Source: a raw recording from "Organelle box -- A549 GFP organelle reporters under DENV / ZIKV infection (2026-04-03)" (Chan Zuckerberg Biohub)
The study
Live A549 human lung adenocarcinoma cells, each well carrying one GFP-tagged organelle marker, were imaged in 3D every 6 h on a spinning-disk confocal, in two uninfected wells, one Dengue-virus well and one Zika-virus well. Filming began a few hours after virus was added to the infected wells; the dose is not given.

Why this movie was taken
It is one uninfected control field (well A2) among 34 fields with this marker (16 uninfected, 9 Dengue, 9 Zika), collected for comparison between conditions. Left: GFP-tagged NCLN, an endoplasmic reticulum marker, as a maximum projection that may not span the whole cell depth. Right: label-free phase, one plane of the same field. Scale 0.352 µm per pixel. There are only 4 frames, at 0, 6, 12 and 18 h after the first, so cells can move, divide or detach unseen between them. GFP is reduced in size and shown at gamma 0.7 with fixed contrast; the brightest parts can saturate. Bleaching, drift and focus are uncorrected. No nuclear or infection channel is shown. Fields of one well may overlap. The recording was not chosen for what it shows and may be uneventful.

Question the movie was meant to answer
Without added virus, do the ER marker's distribution and brightness, and the cells' shape and number, change over 18 h, and how?

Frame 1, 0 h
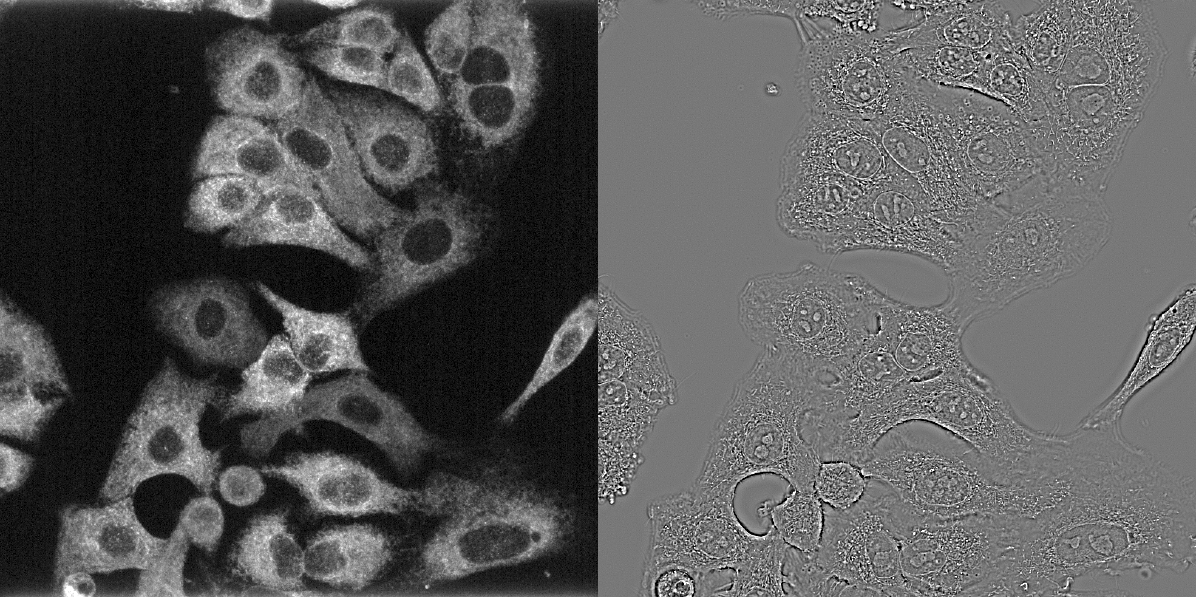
NCLN (nicalin) is an ER membrane protein that, in other work, partners with TMEM147 and NOMO at the ribosome-bound translocon and helps multi-spanning membrane proteins insert and fold (PMC7505659). The GFP tag therefore reports where ER membrane lies and roughly how much tagged protein each cell holds. Dengue and Zika viruses make their polyprotein on this membrane and remodel it into replication compartments, so this virus-free field asks how much ER and cell behaviour vary through growth, crowding and migration alone.

The A549 cells now form loose, subconfluent epithelial islands with free edges and open substrate to spread into. NCLN fills the cytoplasm as a fine, grainy network, dense around the nucleus and thinning toward the flat margins. It outlines many nuclei, as expected because the nuclear envelope is continuous with the ER. Interphase nuclei with nucleoli are clear in phase. Signal differs between neighbours: compact cells are often brighter than spread ones, probably reflecting both cell thickness and expression level. One large cell in the upper island appears binucleate. Two small rounded cells lie side by side in the lower island; they could be recent daughters or poorly attached cells, and one frame cannot decide. Attached interphase cells show no abnormal ER clustering, but a rounded body cut by the lower edge of the field holds saturated, clumped NCLN and is probably a dying or dead cell.

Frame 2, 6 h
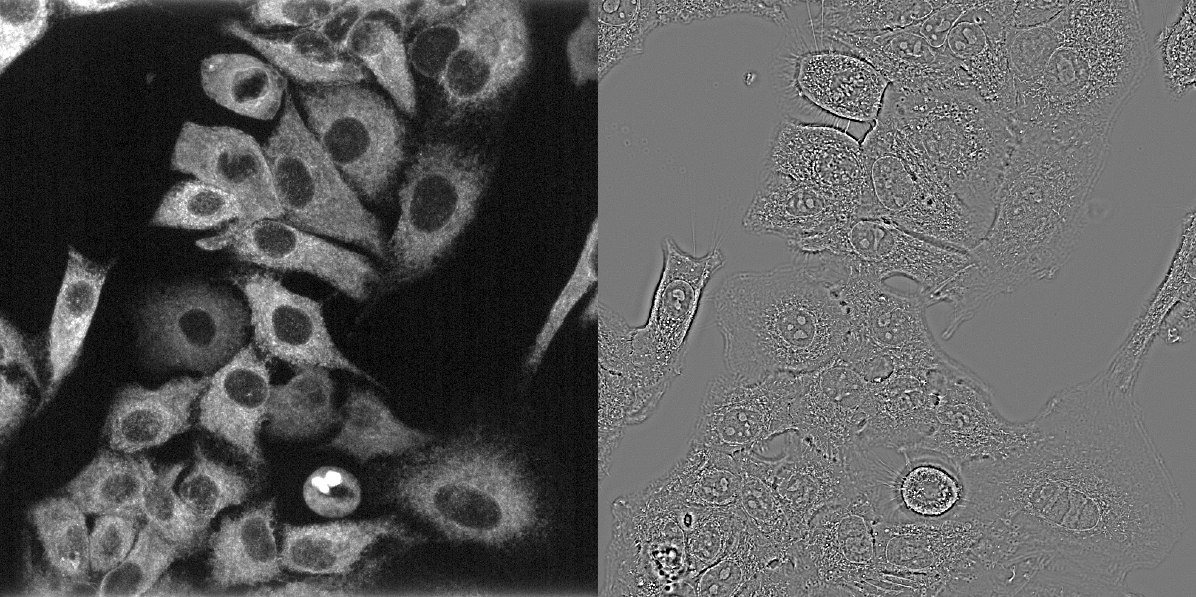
The islands are rearranging and probably dividing while most interphase cells keep a fine perinuclear NCLN network, so this much change needs no added virus. The two small rounded cells are no longer identifiable; flattened, closely packed small cells now occupy that area and the gap beside them has closed. This favours recent daughters that respread, though the link is unseen. Nearby, two adjacent dim cells stand where one long dim cell lay, probably its daughters.

One upper-island cell has probably entered mitosis: it has rounded up on retraction fibres, its nucleolated nucleus is gone from phase, and NCLN is excluded from a dark bar about 13 by 7 µm, as expected if ER is kept off condensed chromosomes and spindle (PMC9066052). In the lower island a second rounded cell, with fibres and a dark oblong zone, stands where a tapered interphase cell lay, but its NCLN saturates in compact clumps. Mitotic ER reorganization alone would not usually do this; aggregated marker, a dying cell or autofluorescence are alternatives. Near the lower edge a phase-dense granular mass with bright NCLN overlies or lies inside a small cell, probably remains of a dead cell.

The dim cell beside the gap has spread wider, yet its perinuclear NCLN is unchanged at about half its bright neighbour's, so spreading has not dimmed it and low expression is likelier. The large cell remains binucleate.

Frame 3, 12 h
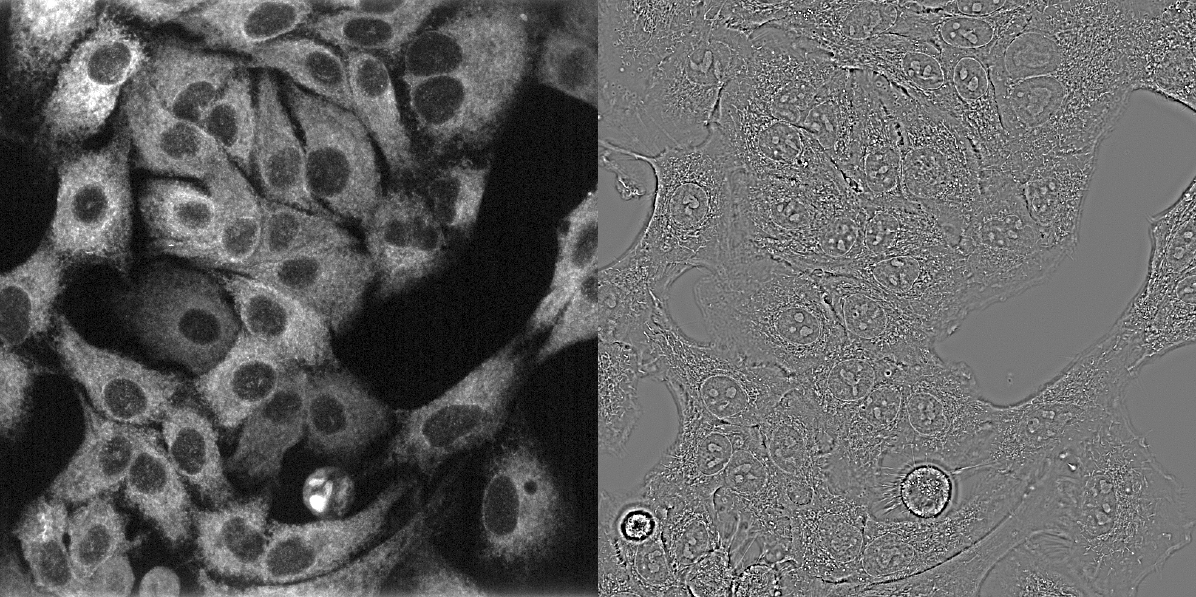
The epithelial islands are joining into a more continuous sheet as cells spread, migrate and probably divide. On the left, polygonal cells now occupy much of the open substrate; one may be the earlier spindle-shaped cell, now spread, but immigration is also possible. Where the probable mitotic cell stood there are now only flattened interphase cells, including closely paired nuclei, which fits mitotic exit and respreading, though the daughters cannot be assigned. At the lower edge two small rounded cells with smooth, even NCLN lie side by side, probably a newly divided pair.

The lower rounded cell, or its replacement at the same spot, is still rounded on fibres, with its saturated NCLN clumps rearranged. If it is one cell, six hours is too long for an ordinary mitosis, favouring arrest or slow death. Near the lower left edge a phase-dense round body with residual clumped NCLN persists among healthy cells, probably a second dead cell.

The dim cell keeps the same perinuclear NCLN level, about half its bright neighbour's, even as neighbours crowd it, so low marker expression probably explains much of its dimness. Elsewhere NCLN keeps its fine perinuclear network at broadly similar brightness, and the binucleate cell persists: crowding has changed cell arrangement more than ER organization.

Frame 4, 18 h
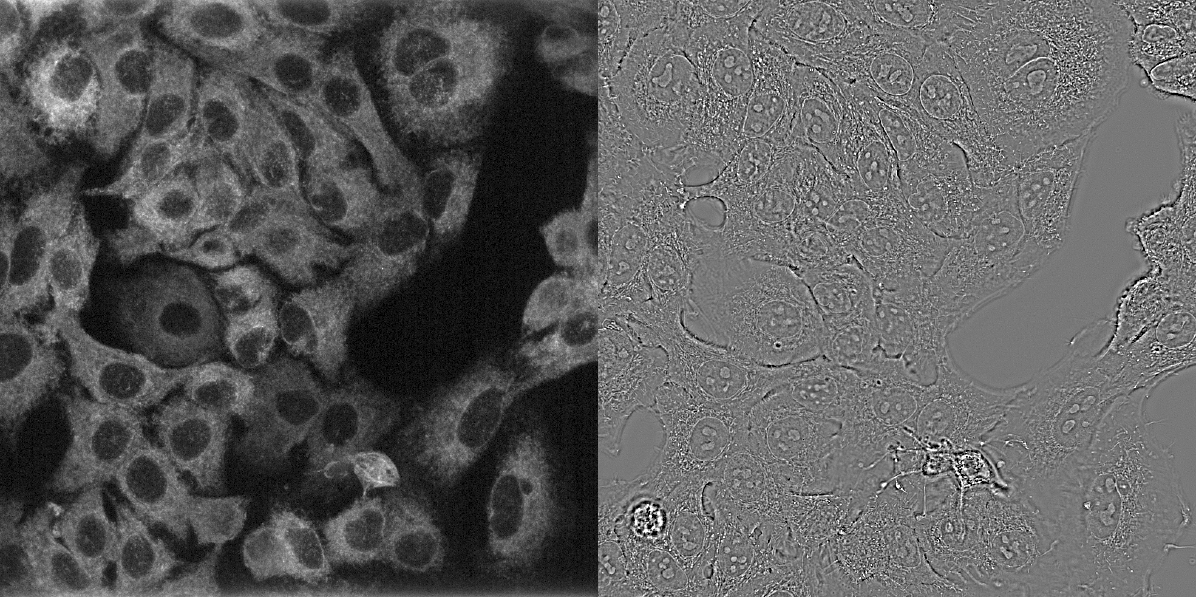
The virus-free A549 cells keep packing into a denser sheet, while the long-rounded lower cell appears to have collapsed. In its place lies a shrunken, angular body with long, branching, beaded processes, and its NCLN is now one small compact mass instead of saturated clumps. This favours slow death over delayed mitosis, although failed respreading is possible and no death marker was used. The phase-dense body near the lower left edge also persists with a little clumped NCLN, so the collapse is not the only sign of cell death here.

On the left, cells have narrowed the gap to the upper island. Beside the dim cell, small cells now sit close together; division probably contributed, but no division is visible and neighbours could have moved in. Closure is uneven, as the large gap on the right remains open. The binucleate cell persists, its nuclei now overlapping.

NCLN keeps its fine perinuclear network and the dim cell stays dim. Most cells are about a fifth fainter than six hours earlier, the dim cell included; phase contrast weakened too, so a focus change is likely and a real loss of marker need not be inferred. Over 18 h, growth and movement changed cell arrangement far more than ER organization, with two abnormal, probably dying or dead cells even without added virus.

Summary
NCLN sits in the ER membrane, where, in other work, it helps multi-spanning proteins fold at the translocon (PMC7505659), so its GFP tag maps the ER and each cell's marker level. At 0 h, virus-free A549 cells formed loose islands, with a fine NCLN network dense around nuclei and thin at the margins. By 6 h, two small rounded cells had given way to flattened neighbours, and a long dim cell to two dim ones. One upper cell was probably in mitosis, rounded on retraction fibres with NCLN excluded from a bar. By 12 h only flattened interphase cells stood there, another small rounded pair had appeared at the lower edge, and spreading cells were joining the islands. By 18 h the sheet was denser, though gaps remained, notably on the right. Division and immigration probably both contributed, but neither was seen directly. A rounded cell with saturated NCLN clumps at 6 and 12 h was replaced at 18 h by a shrunken body with beaded processes, probably a slowly dying cell. A second body with clumped NCLN, probably a dead cell, lay near the lower left edge in every frame. Most other cells kept the same ER pattern.

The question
Partly answered. Without added virus, ER distribution stays broadly stable: all four frames show a fine perinuclear network in most cells, and marked clumping is confined to the cell that rounded and the body near the lower left edge. Brightness varies more between cells than over time until 12 h. Cells are about a fifth fainter at 18 h, more than in three other uninfected fields over the same interval (2-9%). Phase contrast fell only in this field, which points to focus more than to bleaching or biology. Countable nuclei, including rounded cells, rise from about 27 to 34, 43 and 49, and shapes shift from loosely arranged and spread to more closely packed. Six-hour gaps, and cells entering as the view shifts, prevent separating division from immigration. One field cannot set the control range or show how infected wells differ.

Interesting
1. The rounded cell with clumped NCLN (6 and 12 h) may have arrested in mitosis and then died, or may have been dying from the start with marker aggregating. Clumped NCLN in the other probable dead body supports death-linked aggregation. Death is moderately likely; arrest is uncertain. Imaging every 10 minutes with a DNA dye, a caspase reporter and a second ER marker would distinguish these, and an untagged control would test autofluorescence.

2. One dim, elongated cell at 0 h is followed by two adjacent dim cells from 6 h onward. Daughters may inherit low marker expression, so brightness would follow lineage. A separate dim cell kept about half its bright neighbour's perinuclear signal through 12 h as it spread, which also favours expression over thinning. Confidence is low to moderate, because the division was unseen. Lineage tracking with volume-corrected GFP would test it.

3. The large binucleate cell persists throughout without visible division, and its nuclei overlap by 18 h. Failed cytokinesis or fusion could have produced it, and it may have left the cycle. Binucleation is fairly certain; origin and arrest are guesses. A FUCCI cell-cycle reporter, DNA-content measurement and longer filming would help.

